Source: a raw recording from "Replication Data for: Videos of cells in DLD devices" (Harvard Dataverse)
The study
Human MDA-MB-231 breast cancer cells in suspension are flowed through a deterministic lateral displacement (DLD) device, a post array designed to sort particles by size. The device drawing is marked "DC 16UM", inferred to mean a 16 µm critical diameter. The authors filmed the array entrance, the array exit and the outlet reservoirs.

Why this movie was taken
It records the end of the post array at the large-cell outlet; a companion field covers the intermediate- and small-cell outlets. These are different places, not replicates. Grey is transmitted light (inferred); the regular round objects are fixed posts. Green marks cells as coloured by the authors; whether by fluorescence or digital highlighting is not recorded. Flow is left to right, and cells can move half a post spacing or more per frame, so following one cell between frames may be unreliable. Illumination falls off at right. The outlet name, yellow outlet boundary bar and field number 1 are overlays. About 4.1 µm per pixel (inferred). 200 of 500 frames, 10 s of playback; real frame interval and flow rate are unknown. No treatment or stimulus is recorded. Compressed video, repeated frames removed, gamma 0.8.

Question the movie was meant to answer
Where do cells travel at the end of the array relative to the large-cell outlet boundary, and what do those cells look like?

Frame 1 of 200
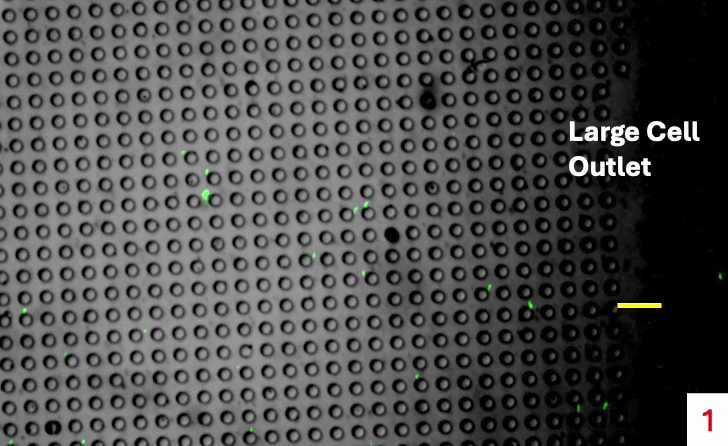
Suspended MDA-MB-231 breast cancer cells, detached and carried passively by flow, are reaching the end of a post array that sorts them mainly by effective size. In DLD devices generally, a cell smaller than the critical diameter follows the streamlines weaving between posts. A larger cell's centre cannot stay in the thin stream hugging each post, so it is bumped sideways along the tilted post rows. Here the rows climb gently downstream, so cells above about 16 µm should be displaced to the large-cell side of the boundary bar. Cells are soft, so squeezing or clumping could change their effective size. The movie tests where the cells actually leave.

At this moment cells are already sparsely spread through the array, with roughly twenty marked objects on both sides of the boundary level and one past the last posts on the large-cell side. Cells still upstream have not yet settled their outlet. Most are small, and many lie beside a post's upstream shoulder, where bumping would bring them. One much larger, bright-rimmed body, roughly 40–50 µm across, sits against a post; it is probably a cluster or an unusually large cell. A single frame cannot show whether it is lodged or passing.

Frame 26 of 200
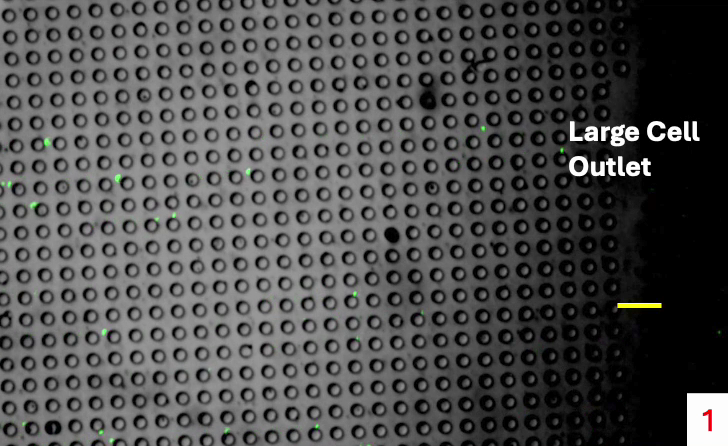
The flow is carrying the large bright-rimmed body out through the array, so it was not lodged. It climbs steadily, roughly parallel to the tilted rows, quickens from about 1.2 to 1.9 post spacings per frame, and clears the last posts well inside the large-cell outlet. That is the path expected in bump mode, where each post keeps a wide body's centre out of the slow stream along its surface.

Several smaller-looking cells climb in a similar way, and some of them also leave on the large-cell side. Their marked crescents may cover only part of each cell, so apparent size is a poor guide to whether they exceed 16 µm. Most tentatively matched neighbours travel at about half to two-thirds of the large body's speed; perhaps its centre rides farther from post surfaces, in faster fluid. Size is not required for speed, however. In the first few frames one small-marked cell catches its companion in the same lane, their marks merge, and it emerges ahead. It then runs at about two spacings per frame near the exit, at least matching the large body there.

New cells keep arriving upstream. A few lie past the posts beyond the boundary, so exit is not exclusively on the large-cell side.

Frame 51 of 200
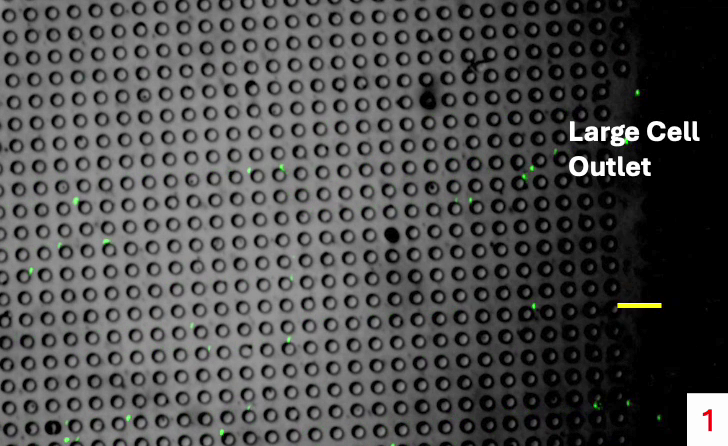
The array keeps steering cells toward the large-cell side, and tentative matches suggest a broad range of cells is being bumped. One strongly marked cell crosses nearly the whole field, climbs about as steeply as the tilted rows or slightly more, and ends just past the last posts, well inside the large-cell outlet. A faint, close pair climbs along the rows too, but at roughly half that speed, and is still among the posts. The speed spread probably reflects how far each cell's centre sits from post surfaces, and its depth between the channel's floor and ceiling; size alone need not explain it.

Starting position also matters. Another cell climbs parallel to the rows from lower down and is only now level with the boundary bar, a few posts from the exit. Several cells reach the exit clearly beyond the bar, so a bumped cell entering the field too low may still miss the outlet. New cells continue to arrive, singly and in loose groups.

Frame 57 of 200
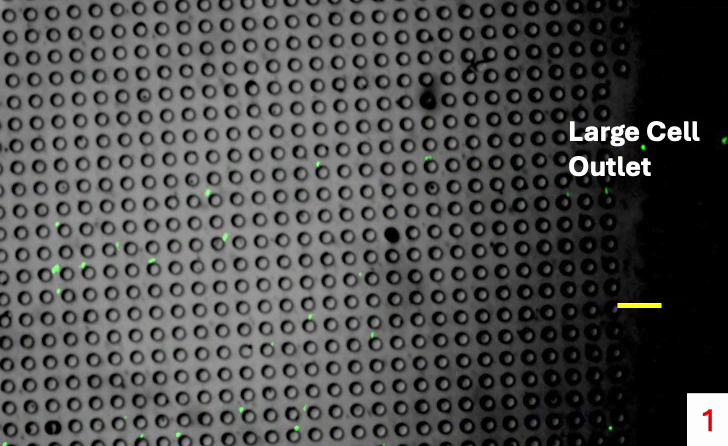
The flow is quickening along the array and stretching the spacing between neighbouring cells, each carried on its own. The faint close pair noted earlier nearly triples its spacing on the way to the exit, yet the trailing cell passes each point about one to one and a half frames after the leader, as it did upstream. Faster flow downstream therefore explains most of the widening; it still argues against a bound doublet, whose spacing would not stretch. Farther upstream, one cell overtakes another a row away. Tentative tracks fall into roughly two paces: about one post spacing per frame, and about half that.

Many slower cells carry small, faint marks, so they may be smaller or ride nearer the floor or ceiling, where fluid is slow. Yet fast and slow cells climb at broadly similar slopes, suggesting that speed and sideways displacement are separate outcomes.

The cell that was level with the bar stops climbing once past the last posts and drifts out along it. With no posts left to bump it, its lateral position is probably set by the outlet flow; its final outlet is ambiguous. Upstream, a cluster of cells arrives together, including one broad, irregular mark, possibly a larger cell or doublet.

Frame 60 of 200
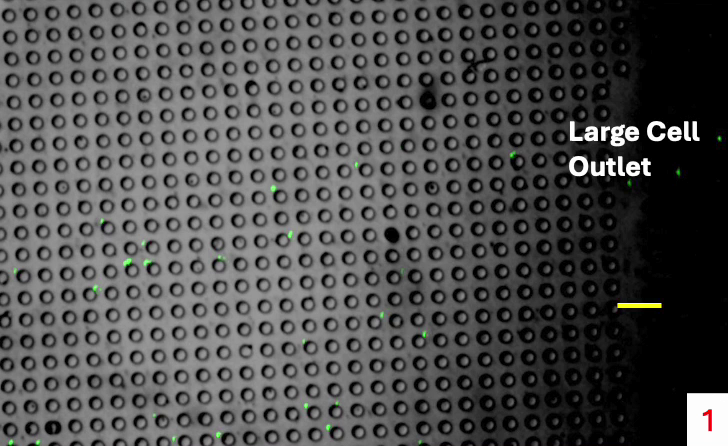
The array is holding cells in their row lanes across successive posts, which is what bumping looks like at close range. The broad, irregular cell and the smaller one ahead of it each advance about three posts, yet both stay just above the same tilted row instead of slipping through to the other side. The broad body keeps its lobes together, so it is more likely a large cell or bound doublet than two cells passing. It also closes in on its neighbour without touching it.

Tentative tracks now span roughly 0.4 to 1.3 post spacings per frame. The spread has two sources. In the upstream half, cells still divide into a slow group at about 0.4 to 0.7 and a fast one near 1.0; the intermediate and highest values come from cells quickening toward the exit. Slow cells with small marks still hold their lanes, which again suggests that speed depends on where a cell sits in the flow.

Beyond the last posts, tentatively matched cells keep moving toward the large-cell side, one more steeply than the rows. With no posts there to bump them, this probably reflects the outlet streamlines. Another cell exits well outside the boundary.

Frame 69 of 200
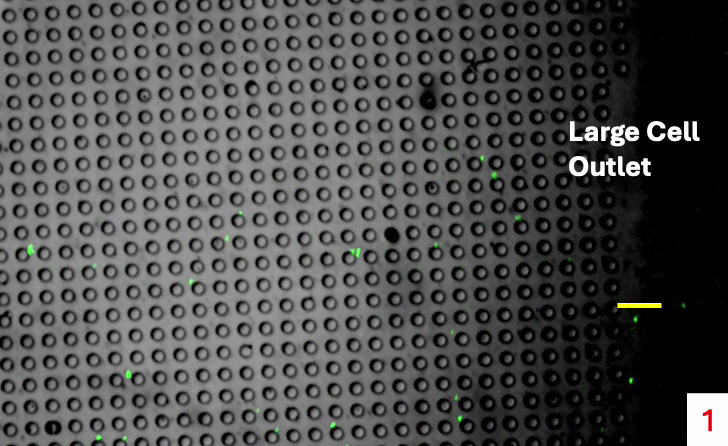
The flow has brought the broad body up against the smaller cell ahead of it, because both share a row lane but the broad one moves faster. It gains about one post spacing over roughly ten posts, until their marks meet, and the pair then keeps its pace above the same tilted row. Touching marks do not prove adhesion, but this shows that an apparent cluster can form by overtaking within the array, not only arrive ready-made.

Elsewhere, tentatively tracked cells differ nearly threefold in speed, yet climb at close to the row slope. A small cell overtakes another one row away, and neither leaves its lane. This strengthens the view that bumping sets direction while position in the flow sets speed.

Starting position again appears to decide the exit. Two cells climbing from below the bar leave at its level and just outside it, and another leaves well outside. Upstream, another broad mark has entered, possibly a large cell or doublet.

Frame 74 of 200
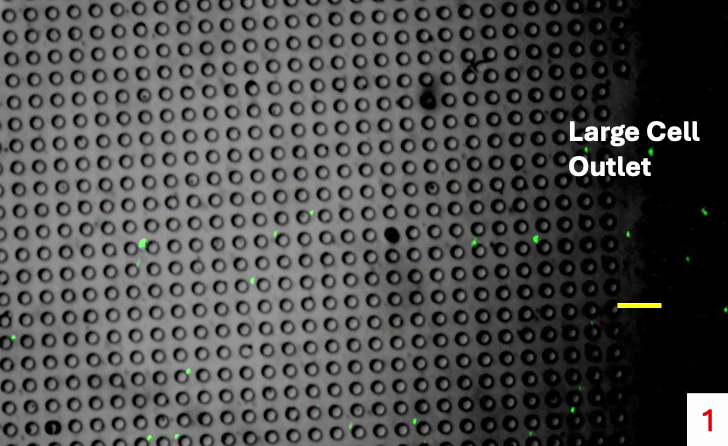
The pair that came together in one row lane has separated, so its contact was a passing encounter, not adhesion. The brighter, probably broader cell now leads by nearly three post spacings. It advanced at about 1.5 to 2 spacings per frame against 1.1 for its companion, yet both climbed along the rows. Fast cells can therefore overtake slower ones even within a shared lane.

The leader and another cell ahead of it also speed up toward the array end, while the broad mark upstream holds about one spacing per frame. Perhaps they move into faster fluid, or the flow itself quickens there.

Four tentatively tracked cells, bright and faint, clear the posts on the large-cell side. A cell just outside the bar nearly stops a short way past the last posts, shifts toward the large-cell side, then speeds away almost level with the bar. The companion outlet field shows slender divider walls starting about there, so it may have paused against the tip of a similar wall hidden in the darkness before slipping to the large-cell side. Its final outlet remains ambiguous.

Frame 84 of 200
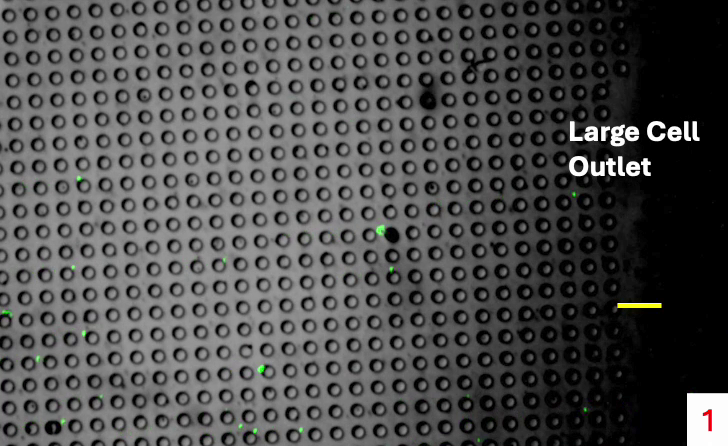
The array is still guiding cells along tilted lanes, but mark size predicts their speed poorly. Tentative tracks put the broad body at about 1.1 post spacings per frame, parallel to its row. It closes on a faint cell in the same lane until the two marks can no longer be separated, a second overtaking encounter that need not mean adhesion.

One of the brightest compact cells, low in the array, is instead the slowest, at about a third of a spacing per frame. It rises over each post's shoulder and dips in the following gap, as expected of close-contact bumping. Riding the slow fluid at post surfaces probably delays it.

Two other cells, one on either side of the boundary, speed up over the last third of the array, favouring locally faster flow over individual lane changes. The two leaders leave inside the large-cell outlet and stop climbing once past the posts; several others leave outside it.

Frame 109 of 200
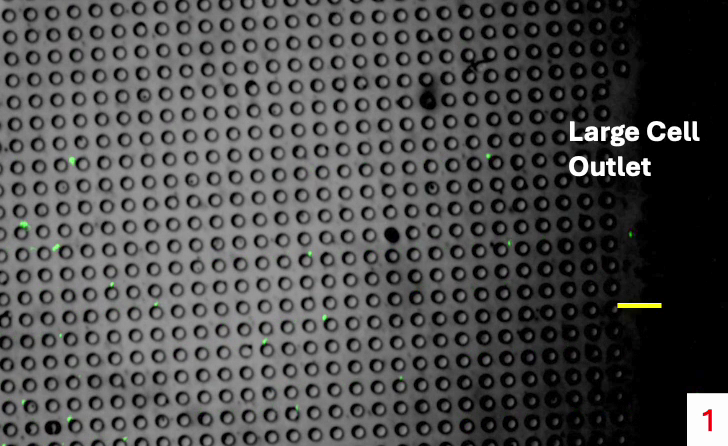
The array's flow is carrying cells faster toward its end, so a cell's pace depends on position rather than being a fixed trait. The earlier note's slowest cell, bright and compact, quickens from about 0.4 to 1.5 post spacings per frame yet keeps climbing near the row slope; being slow was a temporary state. Tentative tracks show smaller gains in several other cells, favouring faster local flow. The compact cell's extra gain probably reflects a move into quicker fluid, away from post surfaces or the floor or ceiling.

The broad body pulls ahead of the faint cell it had met, so this contact was also a passing one. Both leave inside the large-cell outlet.

Bumping can also change a cell's side: an irregular-looking cell enters slightly beyond the bar's level and climbs across it to the large-cell side by the last posts. The compact cell starts lower, climbs almost as far, and exits outside. Its miss therefore reflects its starting position more than failed bumping. More bright cells arrive upstream.

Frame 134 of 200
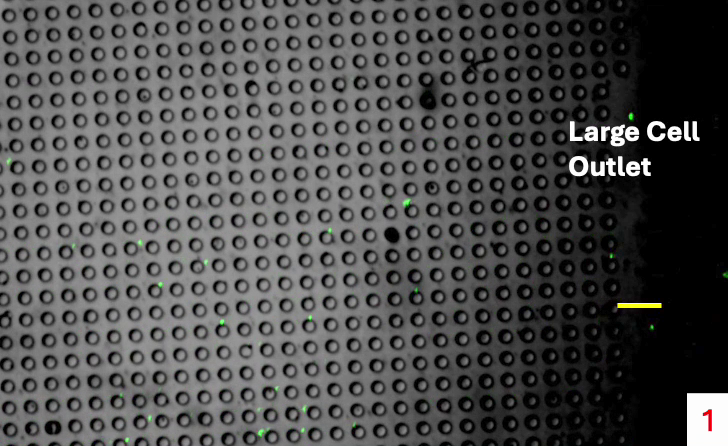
The array keeps bumping cells along its tilted rows, and a cell's breadth again fails to predict its pace. By tentative tracks, the broad cell upstream advances only about 0.6 to 0.8 post spacings per frame, while the irregular cell just ahead starts near 1.1, pulls away and exits inside the large-cell outlet. The broad cell still passes a fainter neighbour one row away, ending over three spacings ahead. This weakens the frame 26 suggestion that large bodies travel faster because their centres stay farther from posts; depth in the channel may matter as much.

Cells in several separate rows speed up toward the exit, one nearly doubling its pace, which supports locally faster flow. One fast cell enters slightly beyond the bar's level and exits clearly inside, so bumping again moves a cell across the boundary. Another only reaches bar level, leaving its outlet ambiguous.

A loose group, including a second broad mark, now lies far outside the bar's level. At the row slope, it probably has too little array left to cross.

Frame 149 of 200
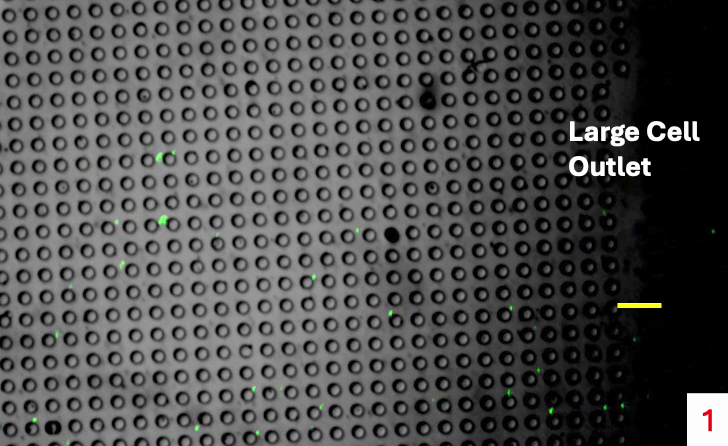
The array is delivering cells according to the lane they already occupy. The broad cell seen earlier among the mid-array posts quickens from about 1 to 1.5 or more post spacings per frame, holds the row slope and leaves well inside the large-cell outlet. The second broad mark, far outside the bar's level, tentatively doubles its pace from about 0.65 to 1.4 spacings per frame and climbs just as steeply. It nears the last posts still far outside, supporting the earlier expectation. Breadth alone therefore does not secure the outlet, and speeding up in such distant lanes favours faster flow near the array end.

Upstream, a very broad, lobed body arrives, its mark about as wide as the gap between posts, so probably a cluster or an unusually large cell. It advances about one spacing per frame and leaves a small adjacent cell roughly two spacings behind, so that cell was not bound to it. In a higher lane, a bright cell closes on a slower, smaller-marked one, another likely overtaking encounter.

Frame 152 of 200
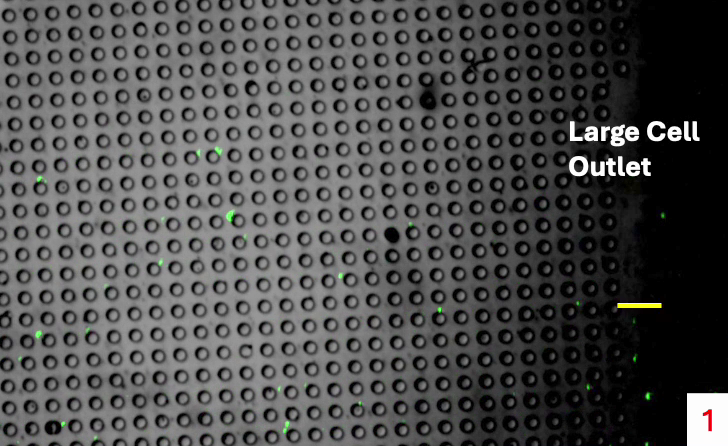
Overtaking is bringing cells together and parting them again within the array. In the high lane, the bright cell gains on its smaller-marked neighbour, their marks meet over a single post, and it emerges about one post spacing ahead. This fits the overtaking expected earlier. It moved about 0.9 spacings per frame against 0.4 for its neighbour, and the quick separation argues against adhesion. Low in the array, another bright cell closes on a slower one until their marks meet; whether they part is not yet visible.

The lobed body instead keeps its outline for over three spacings and climbs parallel to the rows, favouring one large cell or a bound cluster. The smaller cell behind it falls farther back.

One cell leaves well inside the large-cell outlet and stops climbing past the posts. The tentatively matched second broad mark leaves far outside the bar, bearing out the earlier expectation that it would miss. Another cell nears the last posts at bar level, its outlet unresolved.

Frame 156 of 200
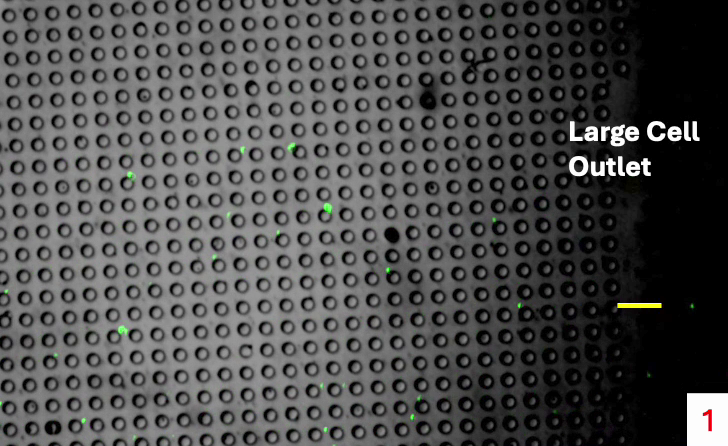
Cells are advancing along shared lanes at different speeds, so contacts form and dissolve. Low in the array, the pair whose marks had met now parts: the brighter cell emerges about four post spacings ahead, moving near 1.4 spacings per frame against 0.45. That settles the open question in favour of passing. The high-lane pair also keeps separating.

Upstream, a bright cell closes from about two spacings to touching a fainter one in its lane, and together they read as one broad mark. Breadth in a single frame may therefore mean two cells in passing.

The lobed body tentatively covers over four spacings, passes a slower cell one row away and still climbs with the rows. It briefly arches over a post's shoulder, yet its lobes stay together, strengthening the case for one large deformable cell or a bound cluster.

The bar-level cell leaves along the bar without further climbing, its outlet still ambiguous; others exit outside it.

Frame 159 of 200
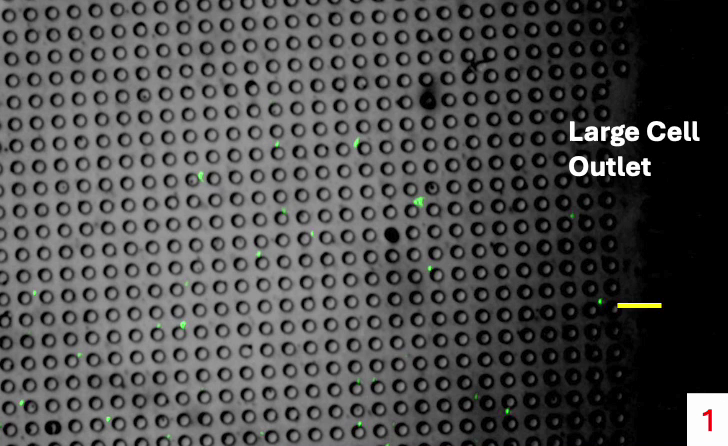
Passing contacts keep dissolving as the flow carries each cell at its own pace. The two cells that read as one broad mark low in the upstream array now part: the brighter emerges about one post spacing ahead, moving near 0.95 spacings per frame against roughly 0.6. This rules out lasting adhesion, and the high-lane pair also widens its gap, from about 2.3 to 3.7 spacings.

The lobed body covers over four spacings, and its outline shifts between compact, notched and angular without splitting. It is therefore probably deforming or tumbling in the gaps, as one soft cell or a bound cluster. It climbs at least as steeply as the rows. Behind it, another bright cell advances nearly level, dipping in the gaps between posts, but has not crossed its row.

Near the exit, one cell heads well inside the large-cell outlet. Another reaches the last posts barely inside the bar, so bumping leaves its outlet unresolved.

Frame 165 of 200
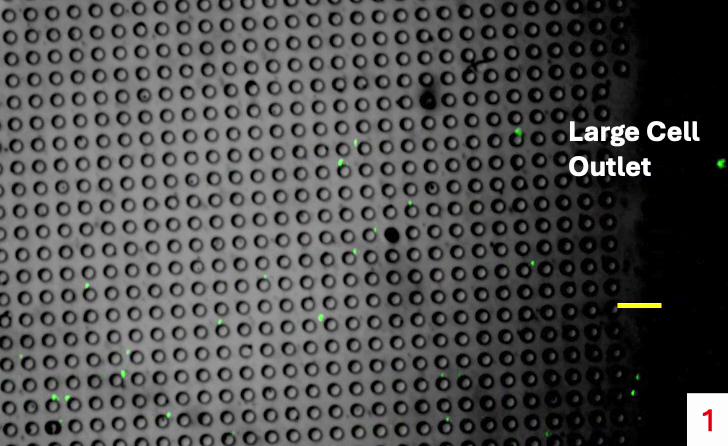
The flow carries the lobed body out well inside the large-cell outlet, still in one piece, as expected for a bumped large cell or bound cluster. It quickens from about 1.4 to 2.2–2.4 post spacings per frame, keeps near the row slope, then climbs more steeply past the posts, probably following outlet streamlines. Its pace is nearly twice that of other bright cells tentatively tracked here, which partly revives the frame 26 idea that very large bodies ride in faster fluid.

Cells also slow on leaving the array. The lobed body and a faint cell below it each lose speed just beyond the last posts, then accelerate; two cells far outside the bar slow there too. Flow probably spreads where the posts end and speeds up again as it gathers toward an outlet, explaining the lingering at frame 74.

The bar-level cell leaves along the bar, its outlet unresolved. The high-lane pair separates to about 7.5 spacings, while two newcomers upstream draw closer.

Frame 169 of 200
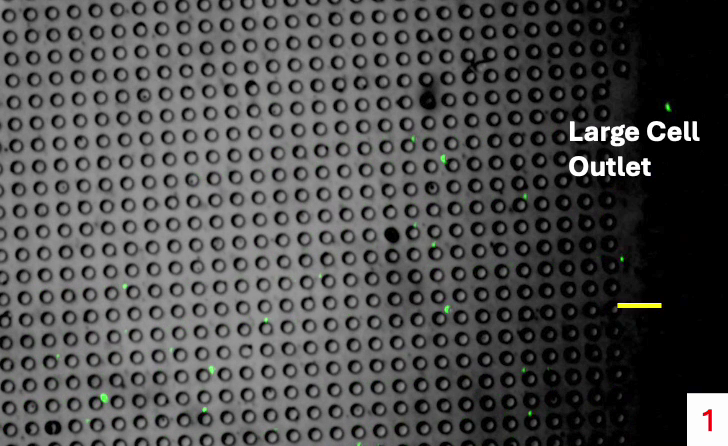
The array delivers another bumped cell well inside the large-cell outlet: the bright leader of the high-lane pair. It covers about 1.6–1.9 post spacings per frame, roughly three-quarters of the lobed body's pace at the same stage and faster than most cells there. Its mark, though smaller than the lobed body's, is itself among the broader ones, so this neither excludes nor proves that size contributes to speed. The mark lengthens, notches and lengthens again, perhaps as the cell tumbles or deforms. Past the posts it climbs more steeply, as the lobed body did, supporting steering by outlet streamlines. It barely slows there, so the slowing noted earlier is not universal.

Its former neighbour, at about 0.65 spacings per frame, is now overtaken from one row below by a brighter cell moving near 1.15; a similar pass occurs low upstream, and no one changes lane.

The two upstream newcomers meet and now read as one broad mark; whether they adhere or are passing is unresolved. A smaller-marked cell clears the last posts about two rows inside the bar, while others leave well outside.

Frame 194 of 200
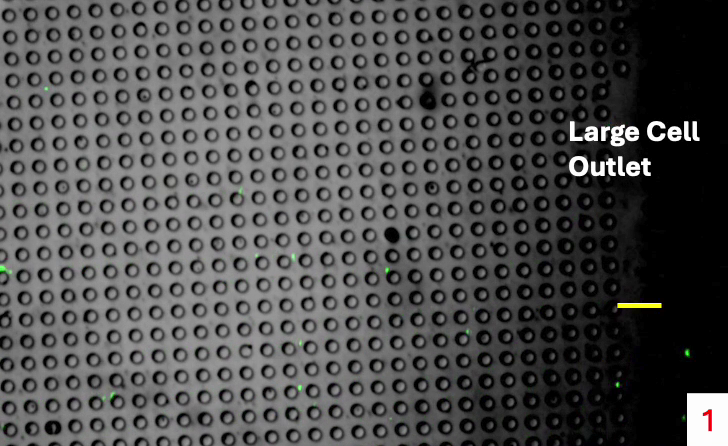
The array sends cells to the same outlet whether they travel fast or slowly, because the bumped lane, not pace, sets the exit. By tentative tracks, the slow, overtaken cell of the old high-lane pair now follows its bright former neighbour out well inside the large-cell outlet, quickening only from about 0.7 to 1.0 post spacings per frame. Two faint cells lower down roughly double or nearly double their pace toward the exit and also leave inside, again favouring faster flow near the array end.

The two upstream newcomers part within a few frames, so their broad mark was another passing contact. The faster one quickens from about 0.7 to nearly 1.9 spacings per frame, yet leaves outside the bar, while its partner is still mid-array. Another cell emerges at bar level, its outlet ambiguous.

Fewer marked cells now occupy the array, probably because delivery is uneven. A very broad body is just entering upstream; whether it is one cell or a cluster is unresolved.

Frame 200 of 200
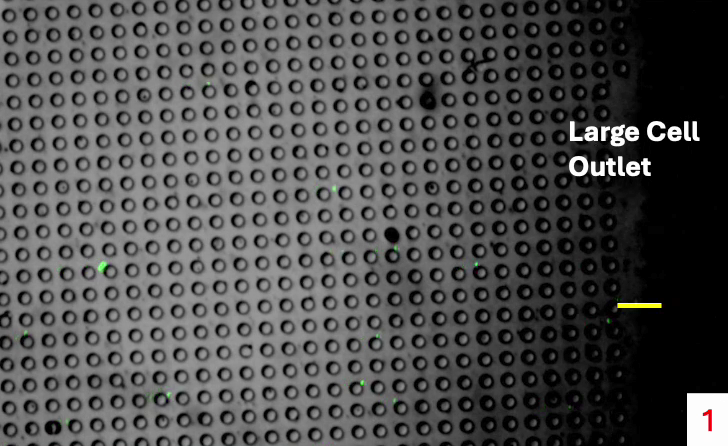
The array is bumping the very broad newcomer along its tilted row as one body. It changes from rounded to upright to bent over a post without splitting, favouring a single soft cell or a bound cluster. A faint mark in its lane falls from about one to two post spacings behind, so that mark is not bound to it. The broad body slows from about 0.8–1.0 to 0.6 spacings per frame, while a tiny-marked cell in the highest occupied lane averages about 1.2. These are exceptions to a loose trend: over the recording, broader marks tended to enter faster, near 0.9 spacings per frame against about 0.5 for the rest, with wide overlap.

Low upstream, a slow pair stays close, its gap fluctuating without clear separation; shared pace or loose attachment remains possible. Near the exit, a faint cell quickens and reaches the last posts just outside the bar. Another, well outside, roughly doubles its pace beyond the posts, as expected if flow gathers there.

The recording ends with cells leaving on both sides of the bar. Lane on entering this field predicts exit better than mark size or pace, but lane may already reflect sorting upstream: broader marks are commoner in the higher lanes.

